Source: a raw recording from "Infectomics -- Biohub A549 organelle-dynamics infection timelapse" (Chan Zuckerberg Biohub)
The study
Live human A549 lung adenocarcinoma cells carrying a fluorescent organelle reporter are filmed in 3D on Mantis, a correlative label-free and light-sheet microscope. With this marker, the archive has 9 uninfected control fields (well A2) and 9 Zika virus fields (well B2, MOI 5).

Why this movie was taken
It is one Zika field from a collection made to follow organelles and infection over time; it was not chosen for what it shows. Top panel, fluorescence: green = TOMM20 (mitochondria), magenta = mCherry viral infection sensor. From general knowledge, not the record, such flavivirus sensors are anchored in the endoplasmic reticulum and move into the nucleus once cut by the viral protease. Bottom panel: label-free phase of the same field, one plane. 55 frames, 30 min apart, 3 to 30 h after infection (taking the archive's 'hours post perturbation' as the first frame); virus addition is not filmed. 0.186 µm per pixel. Fluorescence is a projection that may not span the cells' whole depth, shown at gamma 0.7 with fixed contrast; the brightest parts can saturate. Bleaching, drift and focus are uncorrected. Fields of one well may overlap, so they are not independent replicates.

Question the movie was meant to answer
Do sensor distribution, mitochondria and cell shape change over time after Zika virus is added, and if so when and in which cells?

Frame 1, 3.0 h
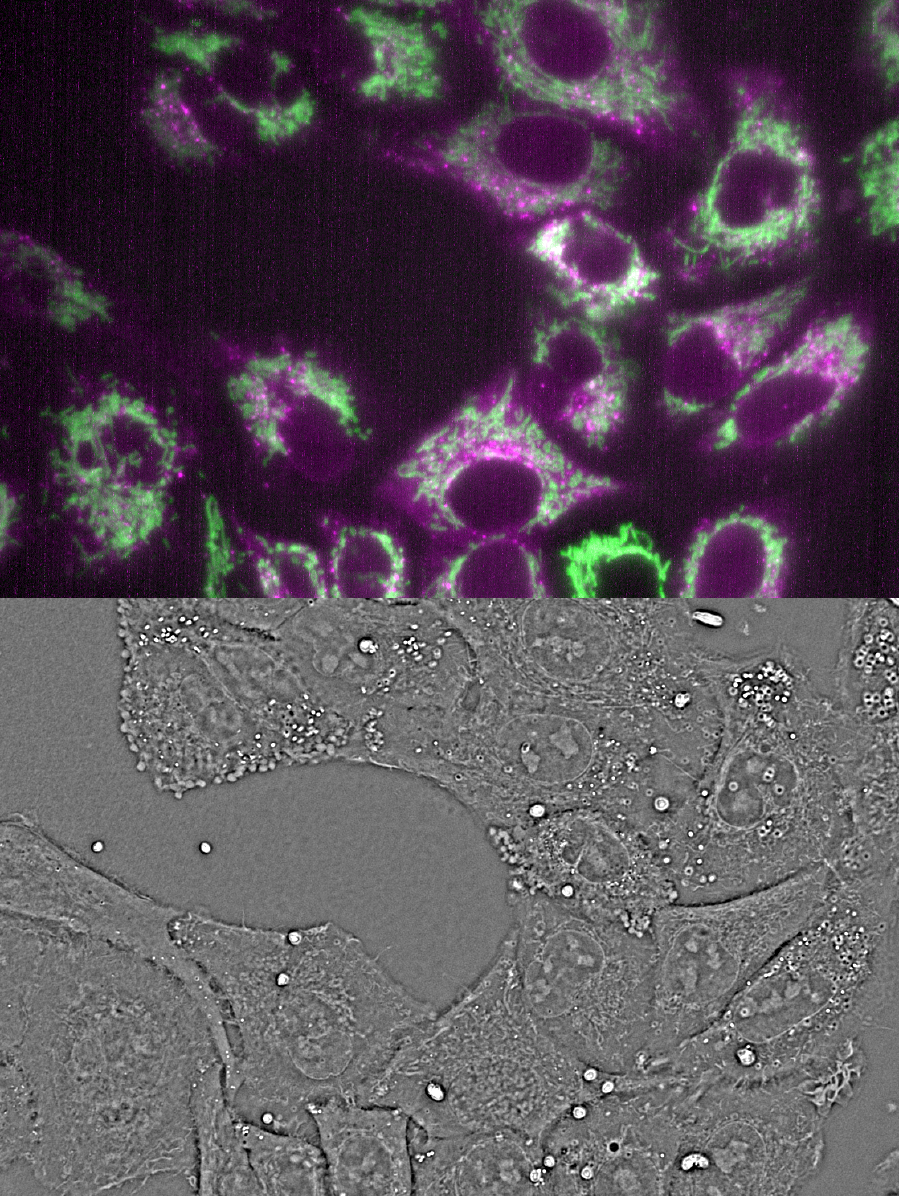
These A549 cells, an epithelial line from lung adenocarcinoma, form a loose sheet around a cell-free gap, and most appear intact and uncommitted to any visible infection response. TOMM20, a receptor of the mitochondrial outer-membrane import machinery, outlines threads and short rods packed around each nucleus, the usual arrangement when microtubules spread a network that constantly fuses and divides. The mCherry sensor lies mainly in the perinuclear cytoplasm and in puncta, leaving nuclei dimmer, as expected if it is still held on the ER; the faint nuclear signal could be out-of-focus light or a little free sensor.

In other work, Zika enters by endocytosis, translates its polyprotein at the ER and remodels that membrane into replication sites. Its NS2B-NS3 protease should then release the sensor to the nucleus, so nuclear gain would report viral translation rather than entry. At 3 h, little protease is expected.

The cells already differ. A small cell beside the gap has compact, intense mitochondrial and sensor signal and a blebbed margin in phase, so it may be stressed independently of Zika. Another, with the strongest TOMM20, shows almost no sensor, so its infection could go unreported. Most nuclei in phase retain smooth outlines and distinct nucleoli.

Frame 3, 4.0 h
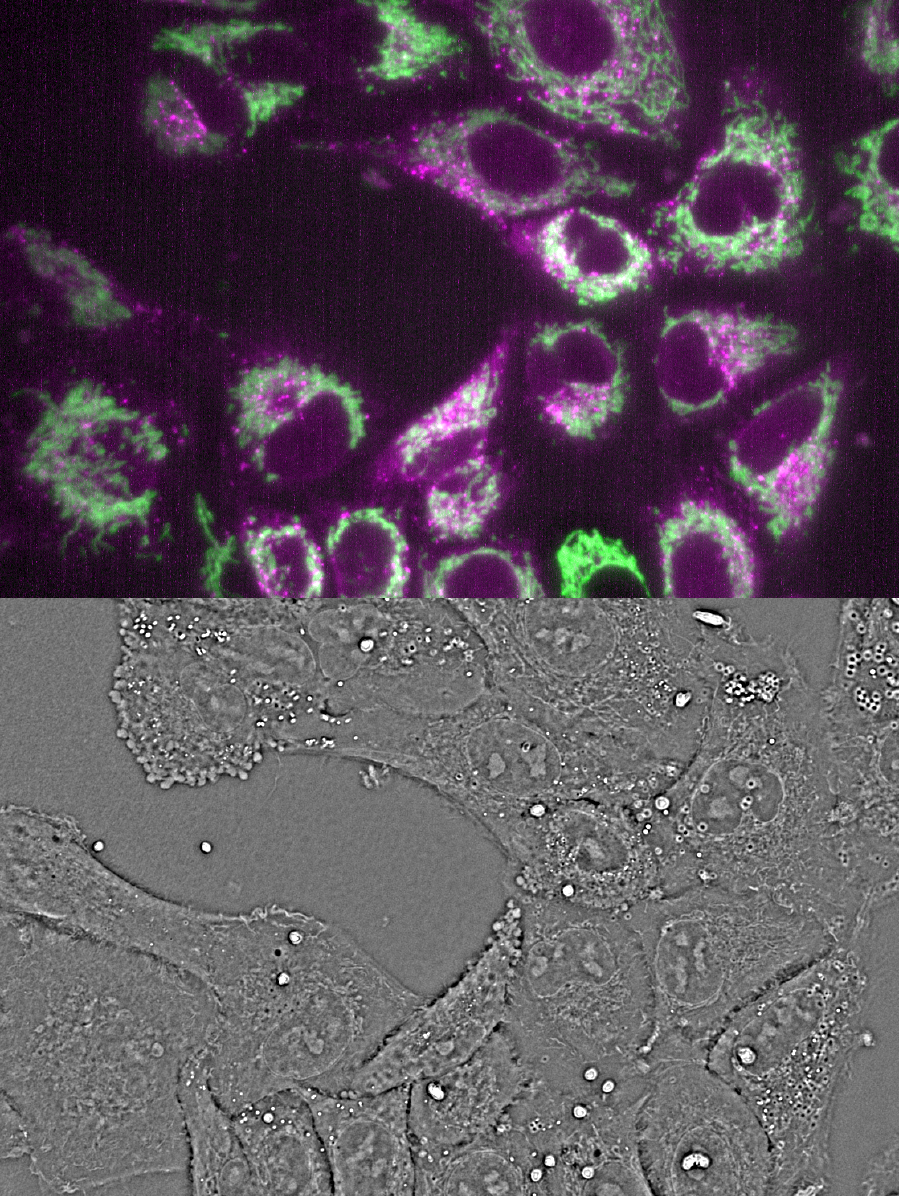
The large cell at the lower edge of the gap divides, showing that cells here still cycle one hour into the recording. At 3.0 h its nuclear region in phase was granular without clear nucleoli, probably prophase. By 3.5 h two small rounded daughters replace it, and by 4.0 h they are respreading, the upper one stretched along the gap with blebs at its tip. TOMM20 marks short, scattered mitochondria in the rounded daughters and denser, longer-looking ones as they flatten. In other cells, mitotic CDK1 activates Drp1 to fragment mitochondria for partitioning, then fusion resumes. This rounding therefore need not be viral.

The small cell I called possibly stressed now has a smoother margin and a more even mitochondrial ring, so its blebbing was reversible; it may itself have divided recently.

Elsewhere the sensor still sits mainly outside dim nuclei, clustering beside several of them, with no clear nuclear gain. Viral protease activity is not yet detectable, which does not exclude infection.

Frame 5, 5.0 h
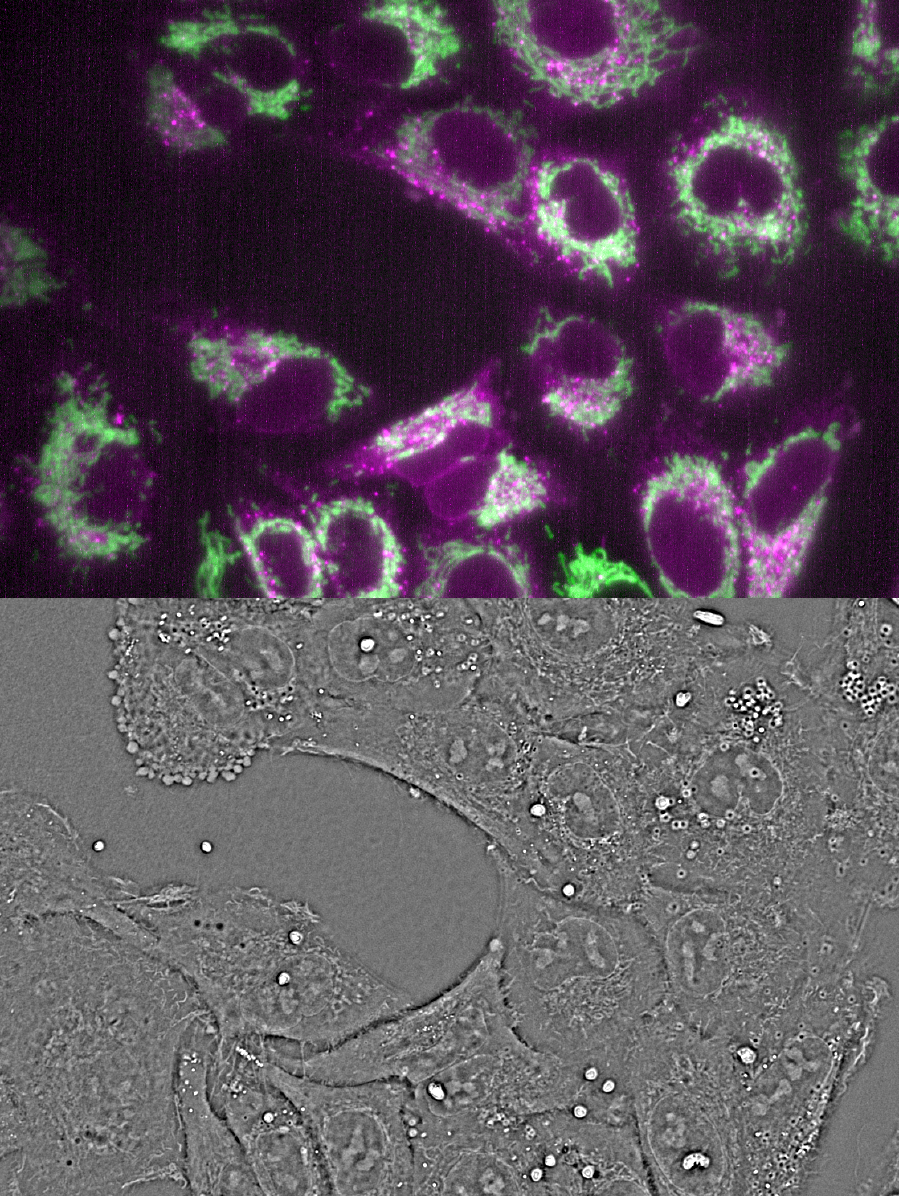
The two daughters are completing mitotic exit: they flatten, the upper one loses most of its tip blebs, and their nuclei become clear ovals facing each other across the new cell border. Mitochondria gather on the sides of these nuclei away from the border, already by 4.5 h. This probably reflects microtubules regrowing from the centrosomes, which the spindle leaves at the far poles. The sensor traces thin lines at the nuclear and cell borders, consistent with ER membrane rebuilding the nuclear envelope. Their modest nuclear signal need not mean cleavage, since mitosis mixes nuclear and cytoplasmic contents.

The once-blebbed small cell keeps spreading: its mitochondrial ring loosens into outward threads and its nucleoli sharpen in phase. That favours recovery, perhaps after its own division, over early viral damage.

Gap-edge cells remain motile, one ruffling while its mitochondria shift to one side of the nucleus. Non-dividing cells show no clear nuclear sensor gain, so viral protease activity remains undetected.

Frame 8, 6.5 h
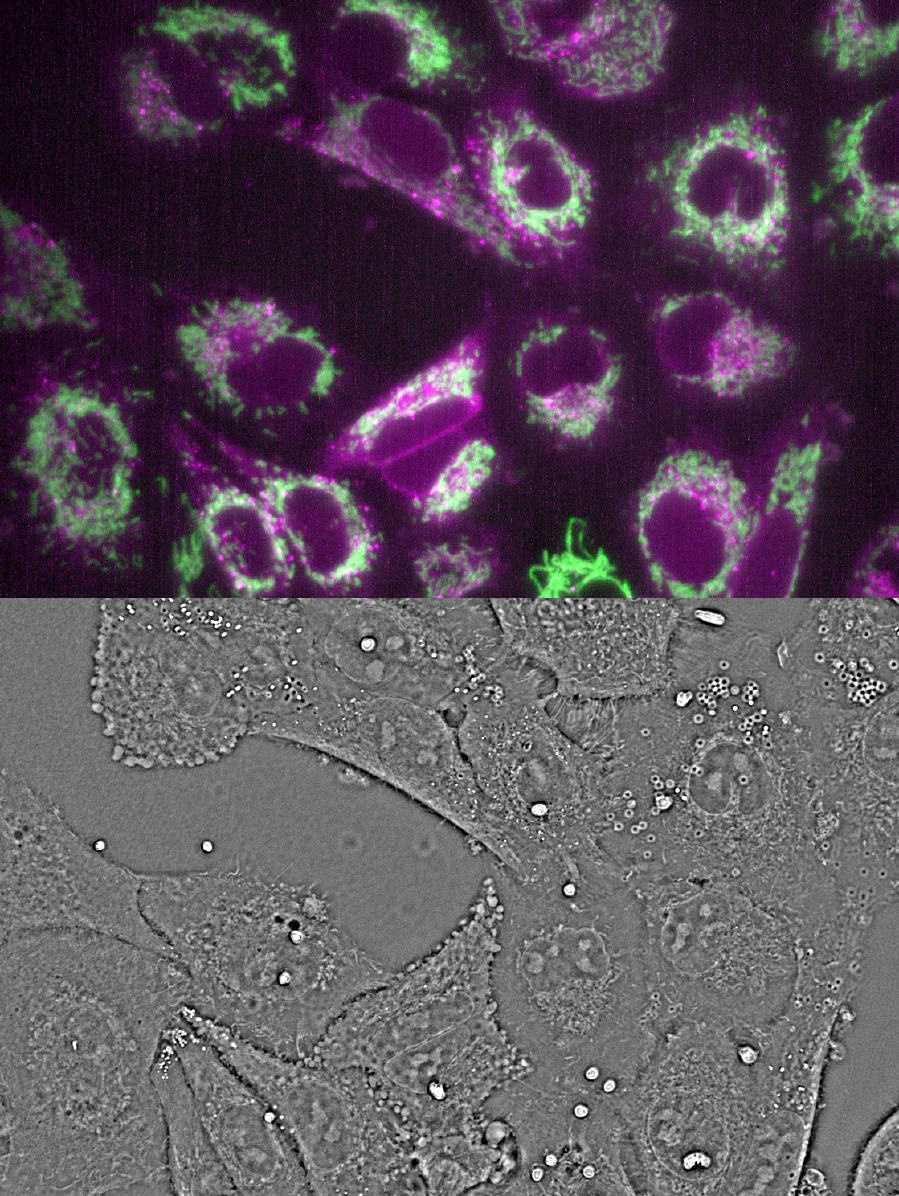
Two more cells enter division while the first daughters begin to bleb. The large cell at the upper field edge still has an oval nucleus with nucleoli at 6.0 h. By 6.5 h it has pulled in, leaving retraction fibres toward its neighbours; its nuclear outline is gone and its mitochondria have become short, as expected when mitotic cells round up and partition a fragmented network. A neighbour just below the daughters also contracts between 6.0 and 6.5 h, with coarse blebs, compact mitochondria and no visible nucleus. It is probably mitotic too, although it lies partly outside the field and stress contraction could look similar.

The daughters' margins, nearly smooth at 5.0 h, turn beaded and blebbed by 6.0 h and stay so, while their nuclei lie flattened along an increasingly straight shared border rich in sensor. Actomyosin contraction with weakened adhesion probably drives this. Uninfected cells in the same experiment also show beaded margins, so it need not be viral.

The sensor-poor cell keeps long mitochondrial loops and other spread cells keep threads, so shortening belongs mainly to rounding cells rather than a general shift to fission. The daughters' nuclear sensor is about 0.4 of the cytoplasmic level, like daughters in uninfected fields, so viral protease activity remains undetected.

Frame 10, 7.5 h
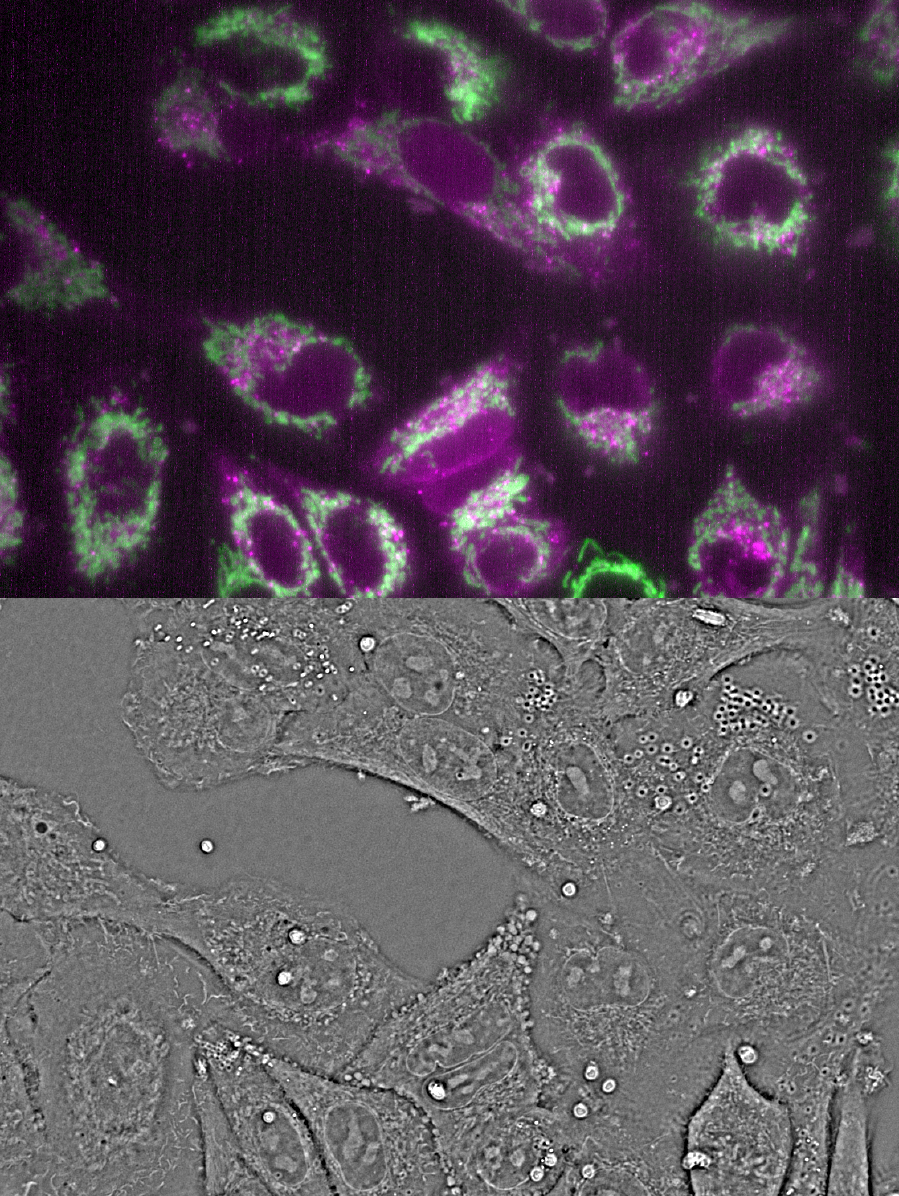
The large cell at the upper edge completes its division. Two separate bodies with short mitochondria lie side by side at 7.0 h, and by 7.5 h each holds a nucleus, the right one still drawn out into a tail as it respreads. The neighbour below the first daughters also flattens again, with a small clear nucleus ringed by threadlike mitochondria. It is probably one of two daughters, the sister lying out of view. Shortened mitochondria were therefore a passing feature of mitosis in these cells.

Reversible blebbing continues without division: the cell at the upper left edge of the gap loses its beaded margin by 7.0 h, while the first daughters remain blebbed as their nucleoli sharpen and the sensor along their shared border fades.

The cell at the lower right contracts between 7.0 and 7.5 h: its outline becomes pointed, its neighbours separate, its nucleus blurs in phase and bright sensor collects near it. It is probably preparing for mitosis, though stress or early infection is possible.

The elongated cell along the upper rim gives the first hint of sensor shift. Its nuclear level rises from about 0.4 of the cytoplasmic level at 5.0 h to about 0.8, without division. Part of this comes from a falling cytoplasmic signal, so protease cleavage is possible rather than shown; most other nuclei stay dim.

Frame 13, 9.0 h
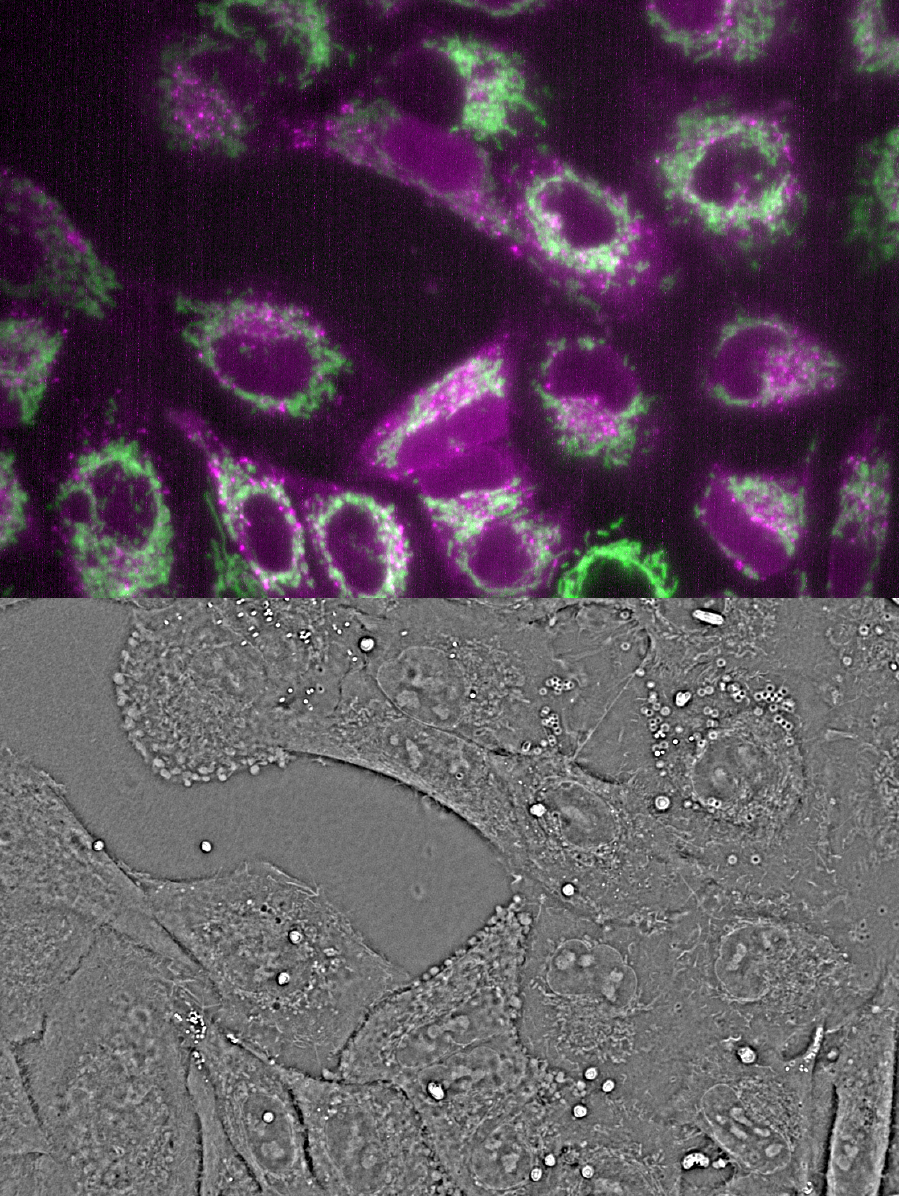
The contracted cell beside the lower field edge was most likely entering mitosis, which now outweighs stress or early infection. At 8.0 h it is a small sphere with short mitochondria at its periphery and sensor clusters on either side of a darker zone, possibly chromosomes. By 8.5 h it respreads with a clear flattened nucleus, and by 9.0 h phase shows nucleoli and TOMM20 a network gathered on one side, repeating the asymmetry of the earlier daughters. It is probably one of two daughters, the sister lying out of view; the split itself was not captured.

Its nuclear sensor is about half the cytoplasmic level, hardly more than before it rounded and close to daughters in uninfected fields. Division alone has therefore not filled this nucleus.

The undivided upper-rim cell now shows a clear gain. Its nuclear sensor is almost twice its 5.0 h level and matches its cytoplasm, beyond the uninfected nuclei measured for comparison. Release of the sensor by viral protease is the likeliest cause, though the movie does not report protease itself.

The cell at the upper left of the gap, smooth until 8.5 h, blebs again by 9.0 h. Mitochondria elsewhere look threadlike and more spread, arguing against lasting fragmentation.

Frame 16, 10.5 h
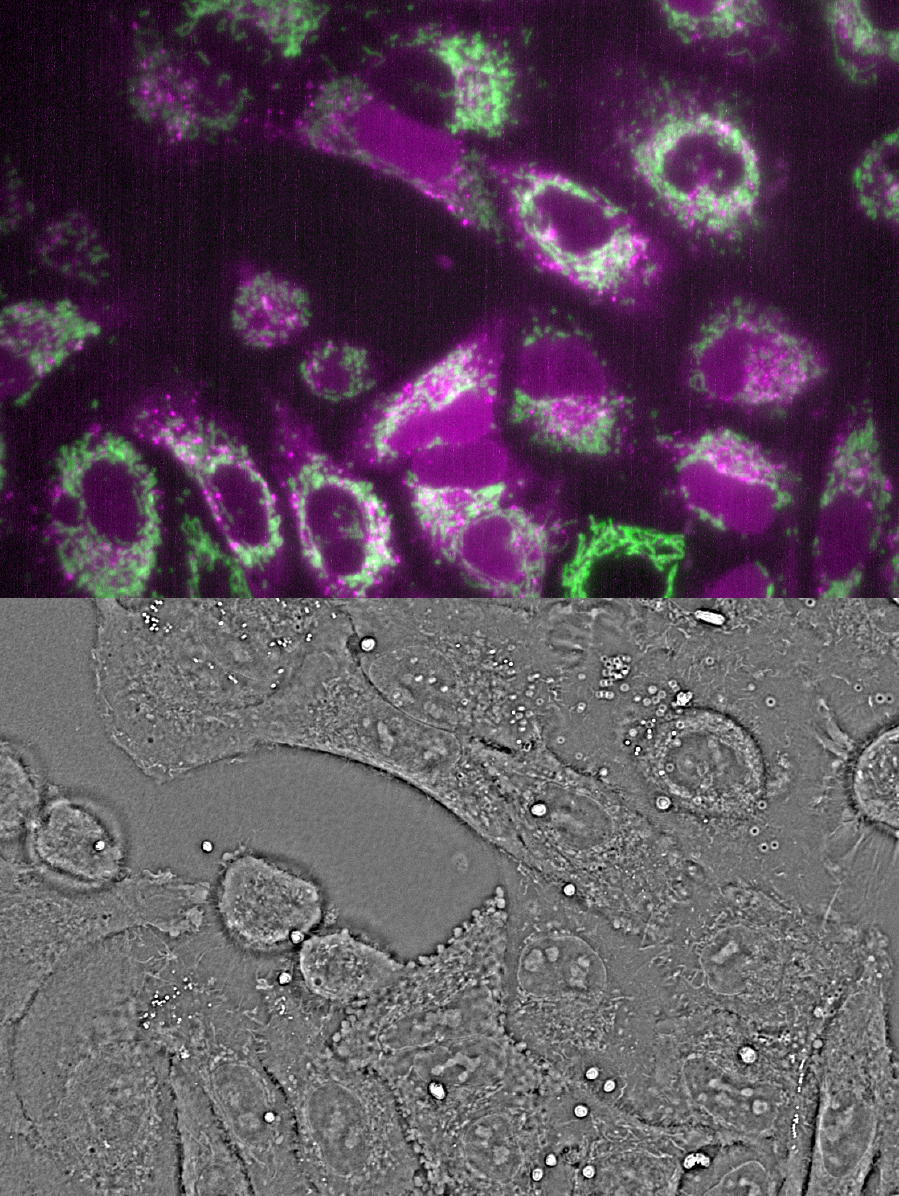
Several cells divide in this interval, and sensor starts to shift in cells that do not. The cell on the lower-left rim of the gap prepares for mitosis at 9.5 h, when TOMM20 and sensor puncta lie over its nuclear region. By 10.0 h it is a sphere held by retraction fibres, and by 10.5 h two rounded daughters sit side by side with short, scattered mitochondria. Its left neighbour rounds at 10.0 h, drawing out a tail, and leaves a touching pair, probably also daughters. A cell at the right edge has rounded by 10.5 h. Cycling therefore continues; the clustering may be chance.

The elongated upper-rim cell now holds more sensor in its nucleus than in its cytoplasm. The two spread cells right of the blebbed daughters follow: between 9.0 and 10.5 h their nuclear sensor rises from about 0.4 and 0.55 to 0.6 and 0.75 of the cytoplasmic level. Neither has divided since filming began, and several ring-shaped networks still enclose dim nuclei, so unequal, early protease cleavage is the best reading. The gain in the second pair is still small enough that focus or free sensor could contribute.

The upper-left cell loses its blebs and spreads again.

